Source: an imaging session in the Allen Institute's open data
# A slow see-saw among the inhibitory cells of visual cortex

One of the eight photographs shown to this mouse did something unusual to its primary visual cortex. Whenever that picture began to repeat, a small group of inhibitory neurons fell quiet within a second. A larger group then began to climb, took about ten seconds to level off, and stayed high until the picture was replaced. The two groups parted in the same way when there was no picture at all. For part of the inhibitory circuit, one natural scene was much like a blank screen.

The see-saw is the clearest case of something general here. Besides answering each flash, these interneurons held a standing level of activity that depended on which picture was repeating and on whether the mouse was running. That level took several flashes to follow a change of picture.

## The circuit and the experiment

Cortical inhibitory neurons come in several families. Parvalbumin cells inhibit the cell bodies of excitatory neurons, and somatostatin cells inhibit their dendrites. VIP cells mainly inhibit other interneurons. Layer 1, just under the surface, has its own residents, many marked by the gene NDNF. The families also inhibit one another, so a stimulus that recruits one can silence another.

In this female mouse, nearly four months old, the calcium indicator jGCaMP8s was targeted to all inhibitory families at once. Eight planes in a column 400 µm wide were imaged about 11 times a second for an hour. The planes at 25 and 60 µm lie roughly in layer 1; those at 105–180 µm and 240–290 µm sample upper and deep layer 2/3. The account rests on 330 cells that stayed in view, with cells seen in two planes counted once. Their molecular identities are unknown, so every family name attached to them below is a guess. Activity is given as percent fluorescence above a slowly moving baseline (ΔF/F), and differences as percentage points.

The mouse was at the first training stage that uses natural images. A picture flashed for 250 ms every 750 ms, with grey between. It repeated, typically for 12 seconds, and then changed; licking at the change earned water. For 52 minutes the mouse ran at a median 23 cm/s, reported 140 of 183 changes (77%) and licked at 15% of repeats. Then it gave up, reporting only 2 of the last 38 changes and sitting almost motionless for the final five minutes. The pictures are known here only by their catalogue numbers.

## One picture tips the balance between two groups

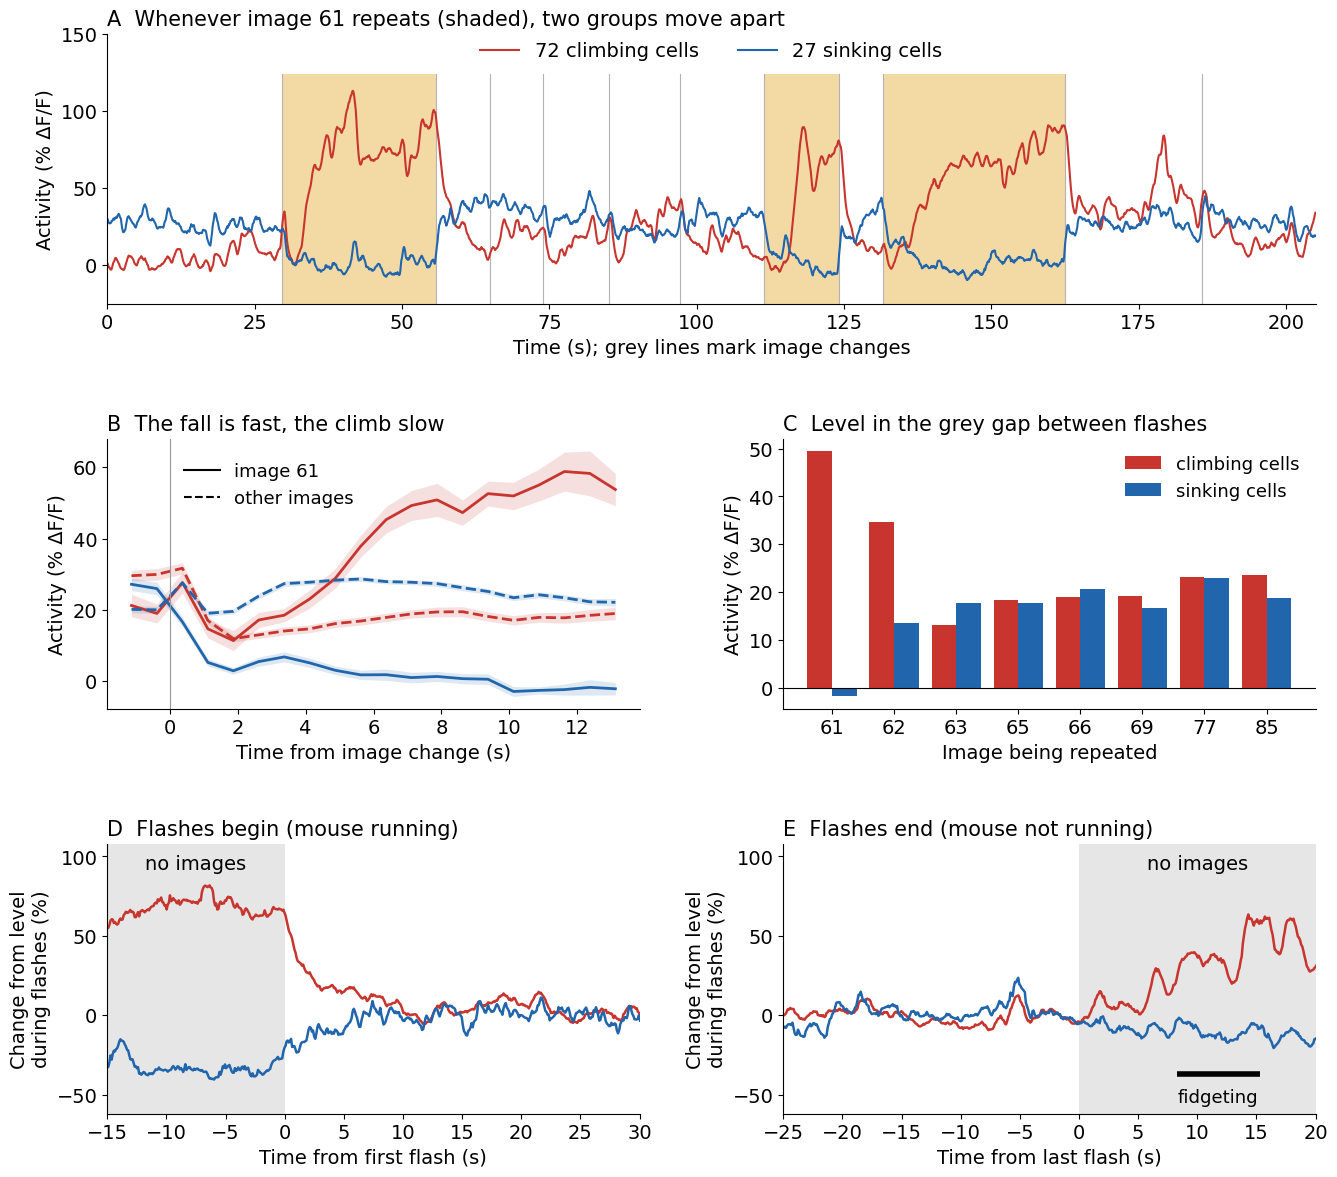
Image 61 raised the activity of 112 cells and lowered that of 64, compared with the other pictures. The cells formed a continuum. Its two ends, where the shift exceeded about 15 points, are called here the climbing cells (72, or 22%) and the sinking cells (27, or 8%). In the grey gaps between flashes, climbing cells sat at 50% ΔF/F during image 61 and 21% otherwise. Sinking cells sat at −3% and 18% (panels A and C). Image 62 lifted the climbing cells about half as far, to 34%, but lowered the sinking cells only slightly.

The groups differed in other ways. Sinking cells answered flashes of the other pictures briskly, by 13 points, and more than half lay in upper layer 2/3. Climbing cells barely answered those flashes, by 2.5 points. They made up 29% of cells down to 155 µm and 13% of those deeper.

They also moved at different speeds (panel B). Sinking cells were halfway to their new level 0.7 seconds after image 61 appeared. Climbing cells needed 5.3 seconds. Some of that delay coincides with the mouse's three-second pause to drink, but the climb continued well after running resumed. When the picture was replaced, climbing cells lost their gain within about two seconds. They also dropped on the three occasions when the mouse missed that change and kept running.

The effect was dependable. In all 24 runs of image 61 while the mouse worked, climbing cells were above their median for other pictures and sinking cells were below theirs. Cells picked from the first half of that period shifted by +21 and −23 points in the second half. Matching running speed left the effect intact. The neuropil, the mesh of processes around the cells, rose by only 4 points near climbing cells and did not fall near sinking cells.

## The same groups part when the pictures stop

The screen showed no pictures for 20 seconds at each end of the recording, which gives an independent test (panels D and E). Before the first flash, climbing cells were a median 67% brighter than in the following minute, and sinking cells 32% dimmer. Across all cells, the shift under image 61 predicted the shift under the blank screen, with a rank correlation of 0.69. The mouse ran much faster before the flashes began, but against similarly fast running during flashes the two groups were still 55% brighter and 24% dimmer.

After the last flash the mouse did not run, yet 66 of the 72 climbing cells rose over the next seconds, typically by 30–40%. Sinking cells fell by 10%, and the remaining cells rose by 15%. This is the weaker test. The match to image 61 across cells was looser (0.44), and the mouse began to fidget after eight seconds, so arousal may have contributed. Each transition happened only once.

Other work offers a mechanism. In visual cortex, somatostatin cells prefer high contrast, while VIP cells prefer low contrast and many are suppressed by high contrast; the two inhibit each other (Millman et al., 2020, eLife). Familiar pictures suppress VIP cells in this task (Garrett et al., 2020, eLife). In auditory cortex, somatostatin cells also inhibit the NDNF cells of layer 1 (Abs et al., 2018, Neuron). My guess is that image 61 offers little contrast in the part of the visual field this column sees. It would then fail to recruit somatostatin cells, the sinking group, and so release VIP and layer 1 cells, the climbing group.

Release is probably not the whole story. A five-second rise is too slow for the simple removal of fast inhibition, and suggests that a neuromodulator or a slow intrinsic current takes part. The climb also seems to need an active animal. It was absent in three of four short runs of image 61 after the mouse had settled, and appeared in the fourth as the mouse fidgeted. Climbing cells answered flashes of image 61 more strongly than other flashes, by 6.5 points against 2.5, which either release or extra excitation could produce. Whether one group actually inhibits the other remains open. With the picture held constant they fluctuated weakly together (correlation 0.1–0.3), riding on swings shared by the whole network.

## Nearly every cell keeps a trace of the repeating picture

Image 61 is the extreme of a general rule. Once a picture had repeated for a few seconds, the level of 312 of the 330 cells still depended on it 350–470 ms after each flash had ended. Allowing for running, licking and drift did not reduce that count. In the median cell, this level spanned 23 points across the eight pictures, nearly as much as the 27 points spanned by the level during the flash. The rise added by a single flash spanned 9.

The pattern across cells during one such gap identified the picture 99% of the time in held-out runs, where chance is 12.5%. Running speed alone gave less than 30%. Neuropil gave 81%, so the signal extends into the surrounding inhibitory processes.

The pattern was slow to turn over. In the first gap after a change it still pointed to the old picture 79% of the time, and to the new one only 19%. By the fourth gap it pointed to the new one 89% of the time. The level is thus a running average over several flashes, and need not be a memory held in spikes, since calcium outlasts firing. What it shows is that each repeating scene builds up its own mix of active interneurons.

Flash preferences were organised more by depth than by sideways distance. The similarity of two cells' preferences, as a correlation, averaged 0.33 for cells 25–75 µm apart in one plane and 0.30 for cells more than 250 µm apart. For cells nearly above one another but more than 150 µm apart in depth, it fell to about 0.1. Image 61 was the favourite of 28% of selective cells down to 180 µm, but of only 6% of the deep ones. The likely reason is that interneurons pool input widely within a layer, while the mix of families and inputs changes between layers.

## Layer 1 saves most of its response for a change

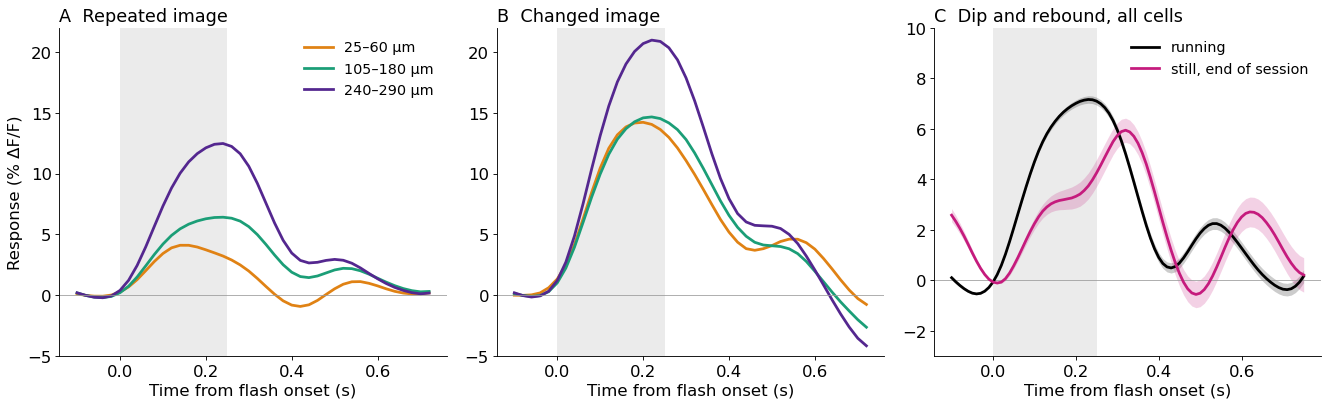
Responses reached half their height 70–90 ms after flash onset. Repeated pictures drove deep cells far better than superficial ones (panel A). They excited 97% of deep cells and suppressed almost none. In layer 1 they excited 61% and suppressed 14%.

A changed picture narrowed this difference (panel B). From repeat to change, the mean response rose from 3.1 to 12.4 points in layer 1, from 5.4 to 12.8 in upper layer 2/3, and from 10.3 to 17.8 in the deep planes. A change thus added a similar 7–9 points at every depth, which quadrupled the layer 1 response but multiplied the deep one by only 1.7. In all, 254 cells responded more to a change, and none responded reliably less. Neuropil probably inflates the responses of dim cells, but the brightest third showed the same contrast, rising from 1.1 to 9.8 points in layer 1 and from 7.6 to 14.1 in the deep planes.

One exposure used up the extra response. After missed changes, when no drinking intervened, the second flash was already back at the repeat level. The length of the preceding run made no difference.

The extra response depended little on what the mouse did. Reported changes evoked 14.7 points and missed ones 13.0, a difference within the noise, with only a marginal advantage for reported changes in deep cells. After the mouse had quit, changes still evoked 11.2 points against 2.5 for repeats. This fits the proposal that depressing synapses supply the change signal in this task (Hu et al., 2021, PLoS Computational Biology). Layer 1 cells may depend mostly on inputs that adapt in this way, while deep cells also receive drive that survives repetition.

## A rebound follows the picture, and comes later at rest

When a picture ended, activity dipped and then rose again with nothing on the screen. This rebound appeared in 122 cells, including 56% of layer 1 cells but only 22% of deep cells. In the running mouse it was clear after four of the pictures (63, 65, 69 and 85). In the still mouse it followed others too, and was largest after image 61.

For those four, in the running mouse, the dip came 180 ms after the picture ended and the rebound peaked at 285 ms (panel C above). In the still mouse they came at 240 and 375 ms, each with an uncertainty of about 10 ms. The rebound also grew, from 1.8 to 3.3 points, even though the response during the picture shrank.

Movement may add to the rebound during running. The mouse tended to brake at those four pictures, and on flashes when its speed held steady the average rebound was less than half as large. But layer 1 cells kept about three-quarters of theirs, and the motionless animal had a strong rebound, so movement cannot be the only cause.

Familiar stimuli are known to set off oscillations near 5 Hz in mouse visual cortex (Gao et al., 2021, Journal of Neuroscience). The rebound here came 0.3 seconds after the main peak in both states, because that peak was also about 90 ms later at rest. It could be one cycle of a related, slower ringing, which starts later at rest but keeps its pace. It could also be a delayed response to the picture's disappearance. With only one flash duration, the session cannot separate the two.

## Drinking looks like a brief rest

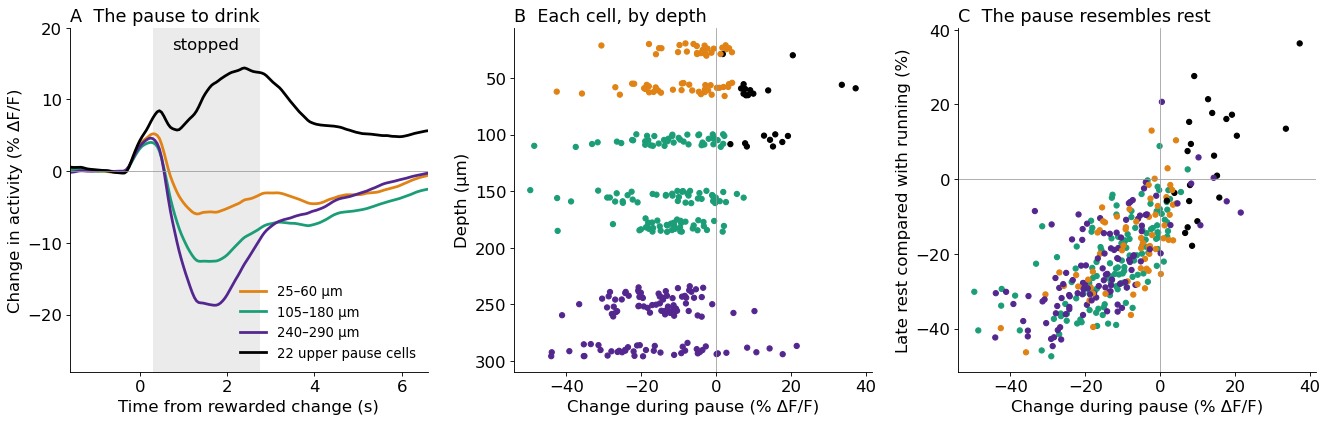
After each reported change the mouse slowed from 27 to about 5 cm/s and drank. Most of the inhibitory network quietened. Between 1.25 and 2.75 seconds after the change, 233 cells (71%) fell below their earlier level (panels A and B). The median fall was 3 points in layer 1, 10 in upper layer 2/3 and 15 in the deep planes. After missed changes it was about 1 point overall.

Twenty-nine cells rose instead, 22 of them at 25–105 µm. Cells picked as rising on alternate trials all rose on the remaining trials. About two-thirds of the superficial risers brightened outright. The deeper ones rose only relative to the dimming neuropil around them, and are less certain.

The risers could be taken for reward cells, since reward activates most VIP cells across the cortex during early learning of an auditory task (Szadai et al., 2022, eLife). The end of this session suggests a plainer reading. As the mouse gave up, it alternated between running and sitting, and sitting dimmed the median cell by 21%. Each cell's change during drinking predicted its change during that sitting, with a rank correlation of 0.75 (panel C). Thirteen of the 22 superficial risers were more active in those rests than in running, against only nine of the other 308 cells. Twenty-seven brief, unrewarded stops during the task also reproduced the pattern (0.78), at about half the size or less.

Much of the apparent reward response is therefore probably a change of state. Interneuron subtypes are known to differ in this respect: most VIP cells prefer running, while some neurogliaform cells and putative layer 1 VIP cells prefer rest (Bugeon et al., 2022, Nature). Those are candidates for the superficial risers. Reward always came with licking and slowing, however, so a true reward signal may be hidden within the pause.

## The mouse's favourite pictures are not the interneurons' favourites

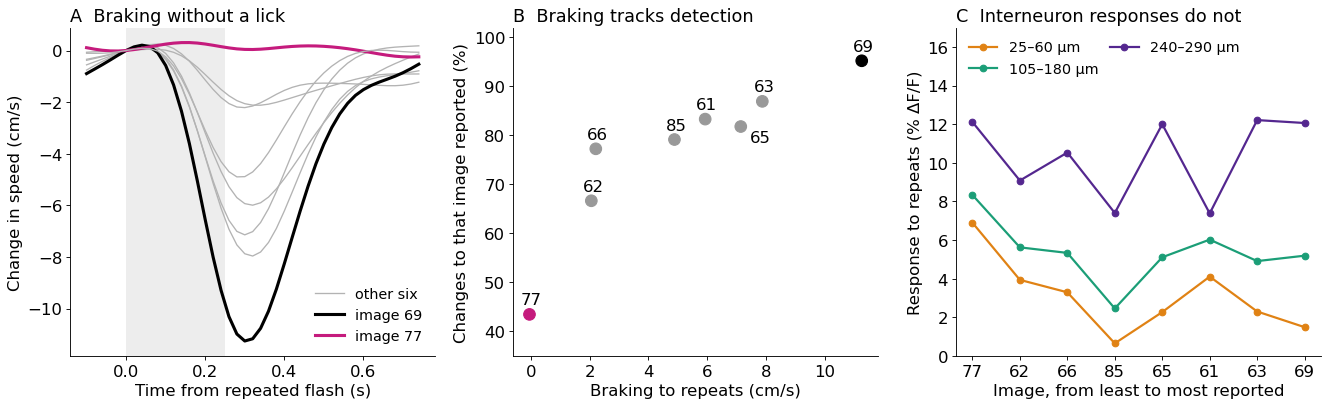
The mouse braked at repeated flashes even when it did not lick, losing an average of 5 cm/s by 300 ms after onset. How hard it braked depended on the picture, from 11 cm/s for image 69 to nothing for image 77 (panel A). The pattern held in both halves of the working period, and when no lick followed for three seconds.

Braking ranked the pictures almost exactly as detection did, with a rank correlation of 0.98 across the eight (panel B). The mouse reported 20 of 21 changes to image 69 but only 10 of 23 to image 77. False licks followed nearly the same order. Each flash seems to launch the start of a response, with a strength that depends on the picture, which the mouse then completes or abandons.

The interneurons' responses to repeats did not share this ranking (panel C). Deep responses showed no clear relation to detection, and layer 1 responses leaned the opposite way (rank correlation −0.52), though eight pictures are too few to establish that. Image 77, which the mouse largely ignored, was the strongest driver of cells down to 180 µm and the favourite of 44% of the selective ones. Some of that preference probably leaks in from the neuropil, which strongly favoured image 77; the brightest cells more often favoured image 61. Superficial inhibition might conceivably hold back the response, but that idea rests on a single picture.

Nor were missed changes unseen by this column. Its activity identified the new picture on 93% of misses and 95% of reported changes. It ranked a missed change as more change-like than a repeat 90% of the time, against 95% for reported changes. At this stage of learning, most misses probably arise beyond this circuit, in a readout that still weighs which picture is present along with whether it has changed.

## How far this reaches

These are correlations from one column in one mouse, and no connection was tested. The focus drifted by 6–9 µm and the median cell brightened by about 60% over the working period, so slow trends cannot be read as learning. Comparisons between work and the final rest are open to that drift. Comparisons between pictures are protected from it because the pictures were interleaved, though any eye or pupil changes that a picture provoked were not examined. The see-saw makes a direct prediction for molecular identification of these cells: sinking cells should be rich in somatostatin, and climbing cells in VIP or layer 1 markers.

